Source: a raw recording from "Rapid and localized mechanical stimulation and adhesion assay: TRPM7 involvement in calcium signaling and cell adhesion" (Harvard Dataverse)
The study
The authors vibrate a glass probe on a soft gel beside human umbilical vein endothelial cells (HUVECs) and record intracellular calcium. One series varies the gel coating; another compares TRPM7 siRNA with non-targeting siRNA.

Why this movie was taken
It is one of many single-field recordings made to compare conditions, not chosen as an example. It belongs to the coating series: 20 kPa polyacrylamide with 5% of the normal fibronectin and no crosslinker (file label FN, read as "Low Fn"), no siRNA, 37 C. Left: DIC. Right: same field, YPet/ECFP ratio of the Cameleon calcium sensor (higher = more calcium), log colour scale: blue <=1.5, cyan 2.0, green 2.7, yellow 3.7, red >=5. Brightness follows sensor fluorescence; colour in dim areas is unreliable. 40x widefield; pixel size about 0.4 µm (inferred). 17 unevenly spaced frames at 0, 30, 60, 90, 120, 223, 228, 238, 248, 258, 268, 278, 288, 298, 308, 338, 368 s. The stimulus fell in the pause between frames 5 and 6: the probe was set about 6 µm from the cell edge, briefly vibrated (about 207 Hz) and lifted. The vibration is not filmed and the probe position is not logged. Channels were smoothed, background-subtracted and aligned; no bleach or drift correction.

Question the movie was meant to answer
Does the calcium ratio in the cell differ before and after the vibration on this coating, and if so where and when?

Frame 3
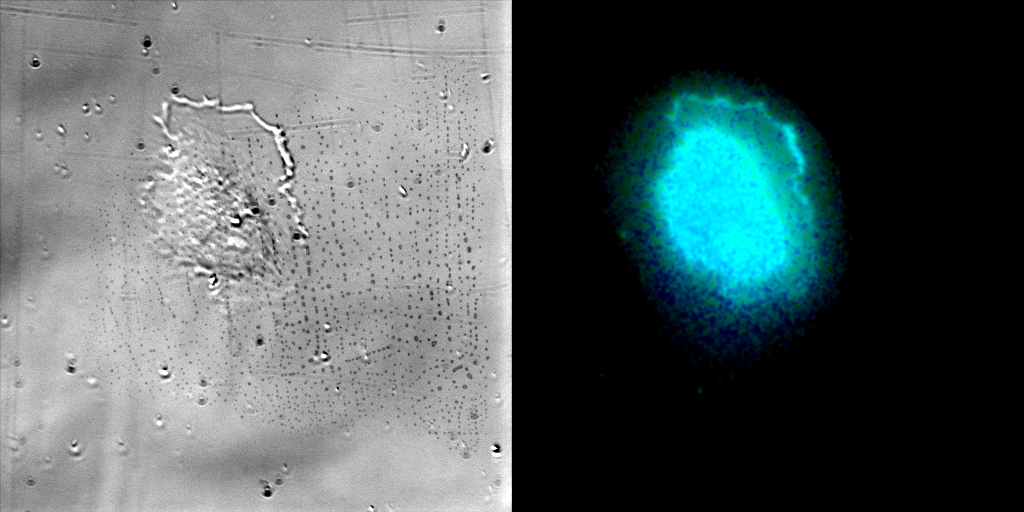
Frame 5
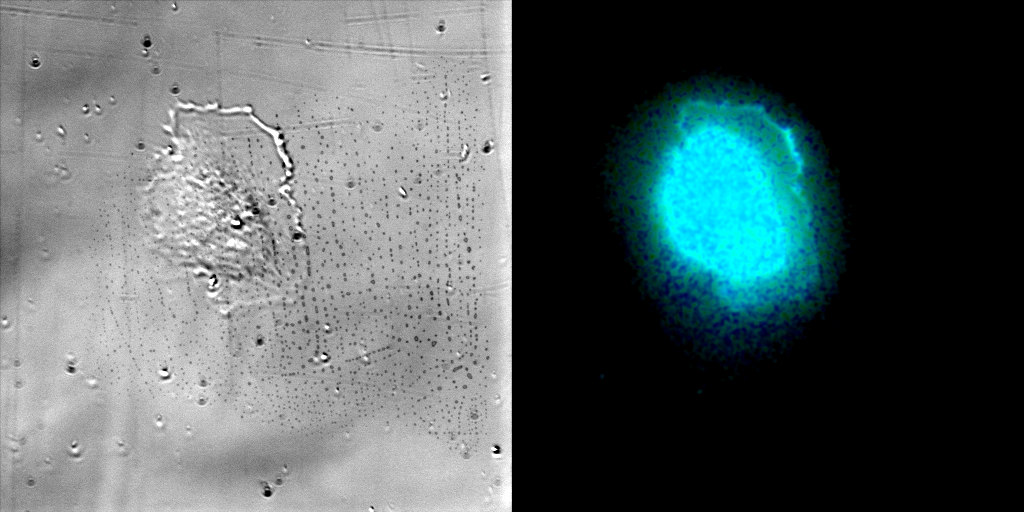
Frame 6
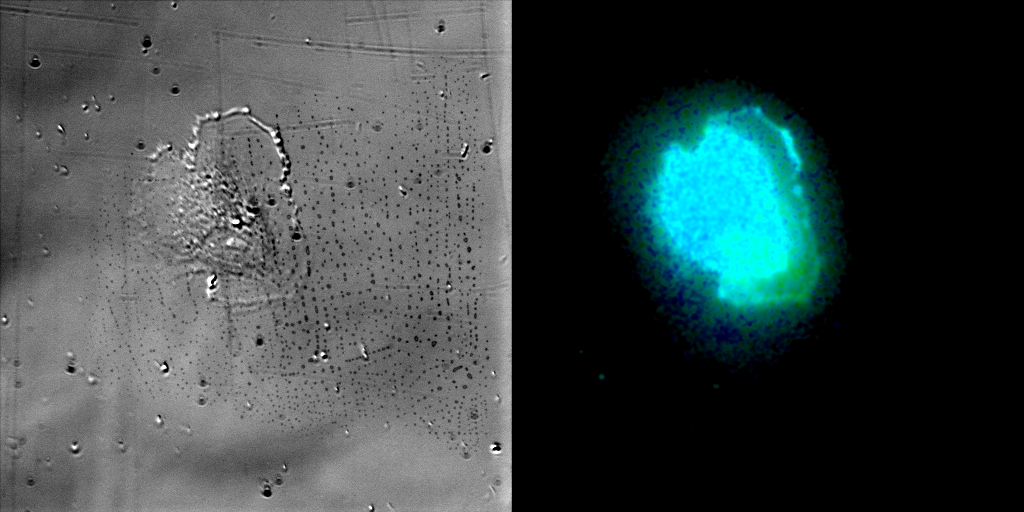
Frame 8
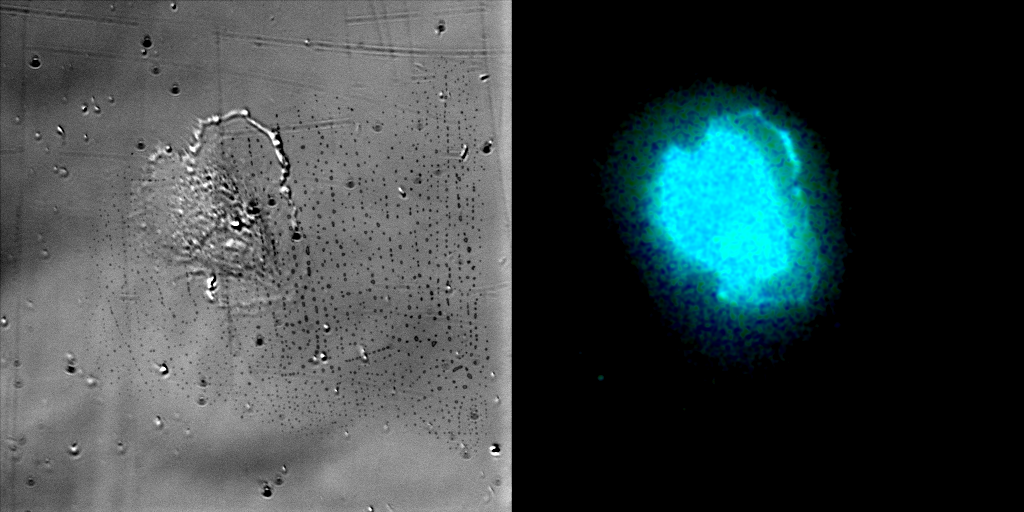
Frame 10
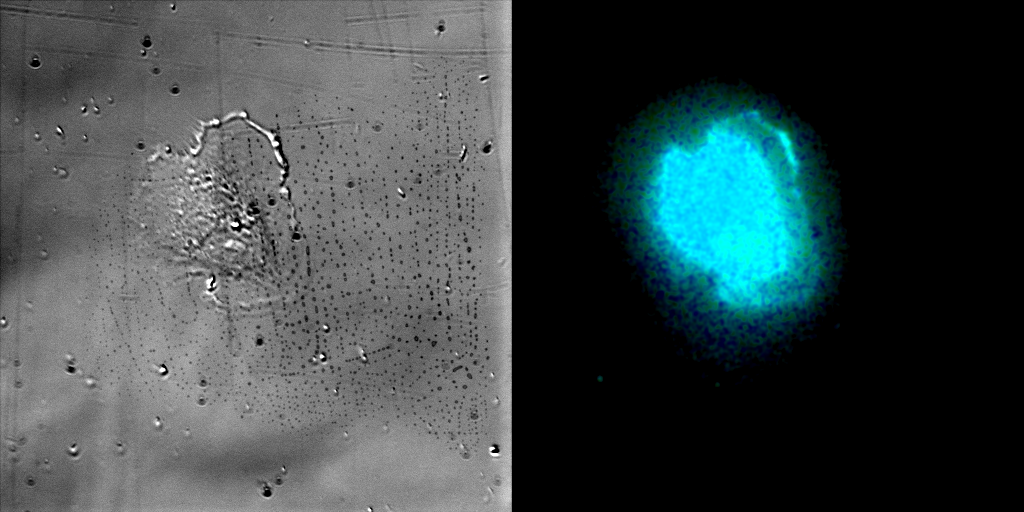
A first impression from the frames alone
Calcium rise confined to one thin end of the cell, without recruiting the thick body or the other thin lamella. Seen: in the first frame after the vibration the Cameleon ratio is raised in this sheet (about 2.15 from about 1.95 in the notes, highest near its outer border), weaker in the next frame and gone in the one after. The adjoining body rises only slightly. The thin lamella behind the main ruffles, with a similarly high surface-to-volume ratio, shows no comparable rise, so thinness alone does not explain the pattern. Known: entry that recruits store release usually spreads through a HUVEC. Inference: entry was restricted to this end and poorly amplified, or a wider response had already cleared everywhere else. Dim signal limits the amplitude estimate.

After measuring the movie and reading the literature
Brief calcium rise only on the probe side
After the gel beside this cell was shaken, calcium rose for about ten seconds in the thin lower edge and hardly at all elsewhere; 5 of 6 cells examined showed such a lower-side rise, and the laboratory had already described local responses beside the probe.

The cause cannot be proved from this movie: the vibration is unfilmed and the probe position unlogged. What can be shown is where and when calcium rose.

The first reader saw a weak, brief rise in one thin end of a low-fibronectin endothelial cell, with no matching rise in the thick body or the other thin lamella. The pixels bear this out. In the right part of the lower sheet the ratio was about 1.94 at baseline, 15.6% higher in the first frame after the stimulus, 8.5% five seconds later and 1.2% after ten more seconds. The upper lamella, equally bright, stayed within 2% of baseline. Held-out baseline frames vary at least four times less. Brightness steps during the pause outlast the ratio change, and drift is at most 0.1 px. Widefield haze and smoothing may widen the gradient and lower its height, but would not make a rise that reverses.

Some measurements qualify the account. The nearest body rises a few per cent, so the response is steeply graded rather than confined. A re-rise of about 2-3% appears at 248 s, and the far third dips 1-2%. The near third's 6.2% would count as non-responsive under the laboratory's 2011 rule.

The likely explanation is plain: the raised end was beside the probe. Five of six measured cells had a local response, and in all five the strongest pixels lay on the lower side of the image, whereas baseline frames pointed in scattered directions. The 2011 paper states that the probe was positioned below the cell. The sixth cell, on an uncoated gel, responded globally. Its first two post-stimulus frames were still cell-wide, which makes an already vanished global transient unlikely here, though not excluded. One cell (other4) also produced a late broad rise with no stimulus logged, peaking at upper left, a reminder that unprompted events occur.

The source paper reports the phenomenon: a transient rise near the probe tip in most cases, weaker farther away, and smaller responses on low fibronectin. The mechanism the first reader suggested, local entry without store amplification, is the 2011 paper's model, based on inhibitors; this movie does not test it.

An apparent extra sensitivity of thin regions was tested a second way. Matched by height above the lower edge, it vanished in one cell and reversed in another, so it is withdrawn. The finding is real, is seen in 5 of 6 cells, and is already in the source paper.

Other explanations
1. Remnant of a cell-wide transient already cleared elsewhere (about 0.06).
- For: the gap before frame 6 is unfilmed. The other4 late rise was broad in frame 21 and much reduced in frame 22, 30 s later, so broad transients can be brief.
- Against: imaging resumed immediately after the probe was lifted. The one global cell was still cell-wide in its first two post-stimulus frames. In other3 the near-third rise grew from 11.4% to 17.3% between the first two frames and stayed local. Needs faster imaging; not excluded.

2. Focus, background, drift, smoothing or dim-signal artefact (about 0.02).
- For: DIC brightness steps from 168 to 115 and sheet brightness from 0.56 to 0.66 at frame 6; the sheet is dim and lies in haze; the movie is widefield, smoothed, background-subtracted and colour-coded.
- Against: those steps persist while the ratio recovers, gel specks shift 0.1 px or less, the equally dim upper lamella is flat. Haze and smoothing would blur the rise and lower its amplitude, and can account for part of the gradient's width, but cannot create a rise that reverses in 15 s.
- The first reader's refutation test, opposite YPet and ECFP changes, could not be run on raw channels. Reconstruction gives YPet up 4-13% and ECFP down 1-9%, depending on the assumed brightness rule; not decisive.

3. Thinness as a general contributor (about 0.07).
- For: at matched distance from the peak, dim exceeds bright in this cell, other2, other3 and other6, mostly not in other4.
- Against: when matched by height above the cell's lower edge, other3 is equal (0.086/0.087, 0.039/0.040), other2 reverses (0.072 dim, 0.132 bright), other6 nearly equal; the first result was a matching effect. The thin upper lamella does not respond.

4. Spontaneous local event unrelated to the stimulus (about 0.02).
- For: the other4 late rise.
- Against: timing at the first post-stimulus frame and lower-side position in 5 of 5 local cells.

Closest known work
Nearest: PMC4422584 (opened), the source paper. Same series, gel, sensor and probe; states the same transient rise near the probe, weaker farther away. Left as new: only the description of this one cell's sheet against its upper lamella, which the probe side explains.

PMC3203865 (opened in passages): same laboratory, HUVECs, Cameleon, probe below the cell. Controls were 80% global and 20% local. EGTA abolished most responses; Gd3+, thapsigargin, U73122 and ML-7 gave mainly local ones; cytochalasin D inhibited global ones. The first reader's 'restricted entry, poorly amplified' idea is this paper's model. Differences: full coating, probe 13 um from the cell, horizontal vibration, no low-fibronectin gels.

PMC4337650 (abstract opening in search only): laser-tweezer traction in human mesenchymal stem cells, ER release without extracellular calcium; different cell and force.

PMC6692577 (abstract opening in search only): local TRPV4 signals and wider store release in endothelium; different stimulus.

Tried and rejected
- Focus/illumination step as cause: rejected, the step persists and the ratio reverts.
- Drift or repeated frames: none found.
- Baseline fluctuation: held-out null far below frame 6 and with scattered directions.
- Insensitive lamella measurement: rejected; brightness matches the sheet and a 15% rise would be seen.
- Thin-over-thick effect: seen with distance-from-peak matching, lost or reversed in other2 and other3 with height matching; withdrawn.
- YPet/ECFP antiphase: cannot be tested on raw channels; reconstruction not decisive.
- A check failed on a missing module and was rerun as a check.

